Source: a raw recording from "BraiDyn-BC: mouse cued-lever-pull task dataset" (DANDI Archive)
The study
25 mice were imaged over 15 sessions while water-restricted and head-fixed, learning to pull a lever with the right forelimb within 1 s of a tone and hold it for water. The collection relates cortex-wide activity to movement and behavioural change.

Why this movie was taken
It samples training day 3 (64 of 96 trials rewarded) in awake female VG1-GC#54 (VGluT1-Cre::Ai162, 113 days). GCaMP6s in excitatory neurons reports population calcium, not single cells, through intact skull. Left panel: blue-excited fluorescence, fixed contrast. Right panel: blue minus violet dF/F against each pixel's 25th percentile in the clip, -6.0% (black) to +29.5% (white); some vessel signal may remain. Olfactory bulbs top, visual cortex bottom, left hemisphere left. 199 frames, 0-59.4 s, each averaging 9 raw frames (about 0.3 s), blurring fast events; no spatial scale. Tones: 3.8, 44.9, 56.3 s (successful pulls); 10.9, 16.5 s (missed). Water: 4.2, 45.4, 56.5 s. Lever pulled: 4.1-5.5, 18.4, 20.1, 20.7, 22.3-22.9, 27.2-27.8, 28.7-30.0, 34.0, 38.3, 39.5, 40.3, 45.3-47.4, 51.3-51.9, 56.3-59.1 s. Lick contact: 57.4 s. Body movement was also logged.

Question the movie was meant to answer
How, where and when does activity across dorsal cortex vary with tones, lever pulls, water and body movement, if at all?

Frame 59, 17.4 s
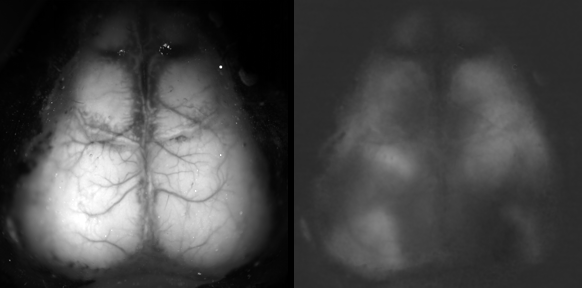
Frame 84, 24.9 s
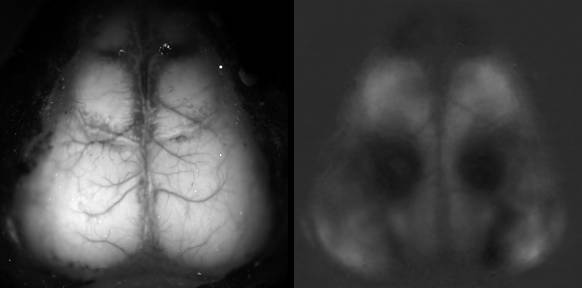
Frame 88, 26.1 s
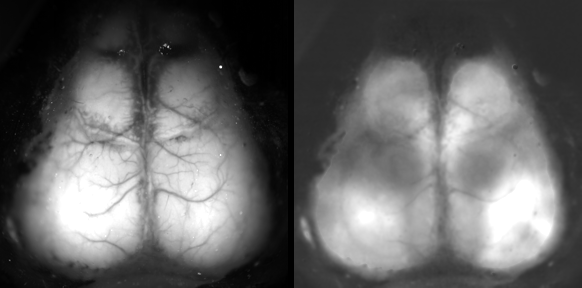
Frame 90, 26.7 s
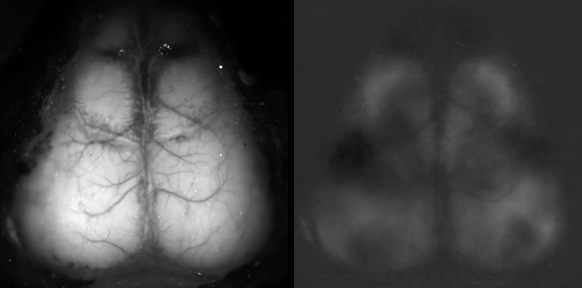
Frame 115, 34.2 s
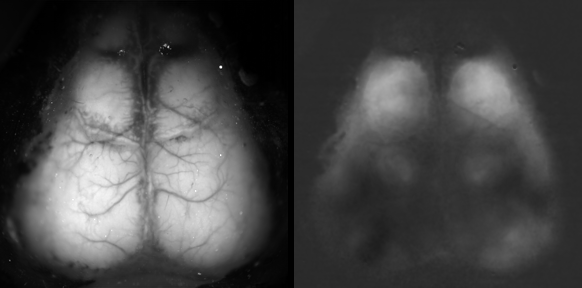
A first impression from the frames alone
Limb somatosensory cortex is cut out of shared bursts as a sharply bounded, bilateral island. At 15.0, 43.5 and 54.9 s almost everything around the limb areas is raised, while two compact, mirror-placed limb patches stay near or little above baseline. At 26.1 and 37.2 s they are only relatively weak. Paired troughs precede the 15.0, 26.1 and 54.9 s bursts. In movement bouts the same patches are the brightest cortex and the surround is quiet. The cortex seems to switch between two nearly complementary maps. Active exclusion of limb cortex, through thalamic gating or local inhibition, is a guess; simple lack of limb input in a still mouse is the main alternative.

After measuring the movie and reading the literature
Limb cortex joins brief awake surges weakly
In one awake mouse, most brief cortex-wide surges reached the touch areas for the limbs more weakly than nearly all other cortex, making them look like dark islands, although they usually still rose a little and the cause is untested.

What could not be tested comes first: no facial video, pupil, EEG, inhibitory or thalamic signal was available, so no mechanism for the dark limb islands is shown. And 'cut out' is too strong, since limb cortex rises in 13 of 15 bursts, by a median 0.42 of the surround's rise.

The islands themselves are real. At 15.0, 43.5 and 54.9 s the surround is at 8-15% while the limb patches are at 0-6% on both sides, also in the uncorrected blue panel. In brief surges limb cortex rises no more than the surround in 18 of 19, and less than half as much in 11 of 19, putting it at the 7th percentile of cortical pixels.

Two signals appear to be added. Limb cortex carries a slow signal that follows body load (rho 0.69; surround 0.05). Brief surges, strongest in visual and frontal cortex, come mainly when limb cortex is low: with the surround itself low, a burst follows within 1.5 s in 61% of limb-low frames and 5.7% of limb-high frames. Yet only 6 of 13 limb troughs lead to a burst, limb and surround correlate positively, and the gap at bursts is no larger than chance alignment gives. So troughs permit surges, and the maps are not complementary. That a low limb level means lack of limb input in a still mouse is inferred.

Across movies, a share below one half is seen in 3 of 3 brief surges in the same mouse at rest, 1 of 2 in mouse 117, 0 of 2 in mouse 85, and 0 of 7 in the same mouse anaesthetised, where limb cortex is among the strongest areas; mouse 124 had no brief surge. The claim is therefore about one awake mouse, with sparse support elsewhere.

Could processing produce it? Violet subtraction did not. The 25th-percentile baseline makes limb levels look closer to zero than their own floor (+3.9 to +7.5% above it), but ratios of rises do not depend on its offset. Averaging to 0.3 s cannot make a fixed bilateral patch but may hide propagation and true event width. A one-minute excerpt cannot give rates for the session.

Aberrant interictal-like events overlap in rate and size but are usually antero-lateral; the source paper reports none. The source text read does not describe these islands. Nearest is PMC7096182, where somatomotor cortex takes a smaller share than medial and visual cortex in ripple-linked events. What is left as new is the event-by-event weak limb share in awake surges and its reversal under anaesthesia, in one mouse.

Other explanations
Different kinds of surge (whisking, face or eye movement, drowsy slow waves) that recruit limb cortex differently (about 15% as the full account; overlaps with the best explanation): for, share ranges -0.13 to 0.96 and mouse 117's case is mainly visual; no state or face measure to test it.

Active exclusion by thalamic gating or local inhibition (about 8%): for, limb share is near the lowest of all cortex in brief awake surges and is reversed under anaesthesia; against, limb rises in 13 of 15 bursts and only 2 fall (-0.11, -0.13). Nothing here measures gating.

Aberrant interictal-like events (about 5%): for, about 0.25 per second, surround peaks to 17%, many half-widths near 0.5 s, overlapping published >0.1 Hz and >10% dF/F; against, published events are mainly antero-lateral, these are visual-dominant, and the source paper says none were seen. The 0.3 s averaging prevents a proper width test.

Processing artefact (about 2%): against, pattern is in blue-only data. See full report for averaging, baseline and excerpt.

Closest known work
Nearest: PMC7096182 (opened by keyword): around sharp-wave ripples in sleep and urethane anaesthesia, medial and visual networks are activated more than the somatomotor network. Same: smaller somatomotor share of shared events. Differs: voltage/glutamate, ripple-triggered averages, not awake task. Left as new: weak limb share event by event in brief awake surges in one mouse, and its reversal in that mouse under anaesthesia.

PMC5401891 (opened by keyword): global waves fall into a few motifs whose incidence changes toward awakening. Same: shared events differ in topography with state. Differs: voltage, sedation to awakening, no limb islands in passages read.

PMC9876570 (opened by keyword): awake ripples, deactivation strongest in retrosplenial cortex; different region.

PMC5883328 (opened by keyword): arousal effects differ by modality; limb cortex not covered in passages read.

PMC5648115 (opened by keyword): awake delta-band connectivity is network-specific, anaesthesia gives front-back anticorrelation; not event-level.

PMC5604087 (opened): large brief aberrant events, mainly antero-lateral.

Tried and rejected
Corrected from my first version: I had written that low limb gain was unique to the main clip (0.59 against 1.35-1.79 elsewhere). That comparison mixed brief surges with slow movement bouts. Sorting by duration shows low shares in brief surges in the same mouse at rest too (3 of 3), while wide events have limb ratios of 1.02-2.36 (median per awake clip other than main; 0.72 in main, n=4). The main clip's high-pass gain also depends on filter width (0.50-0.64).

Tested and unsupported: burst share depends on pre-burst limb level (rho -0.15); limb is further below surround at bursts than chance; artefact through saturation or violet. The automatic burst average found only 1 brief peak in the resting clip and was of little use. Limits of a check: thresholds (1.0 s, 3%) were chosen after seeing the data, and for wide events the 0.9 s look-back misses part of the rise. All ten literature searches used; none named limb islands in awake surges, in an open-access title and abstract index.

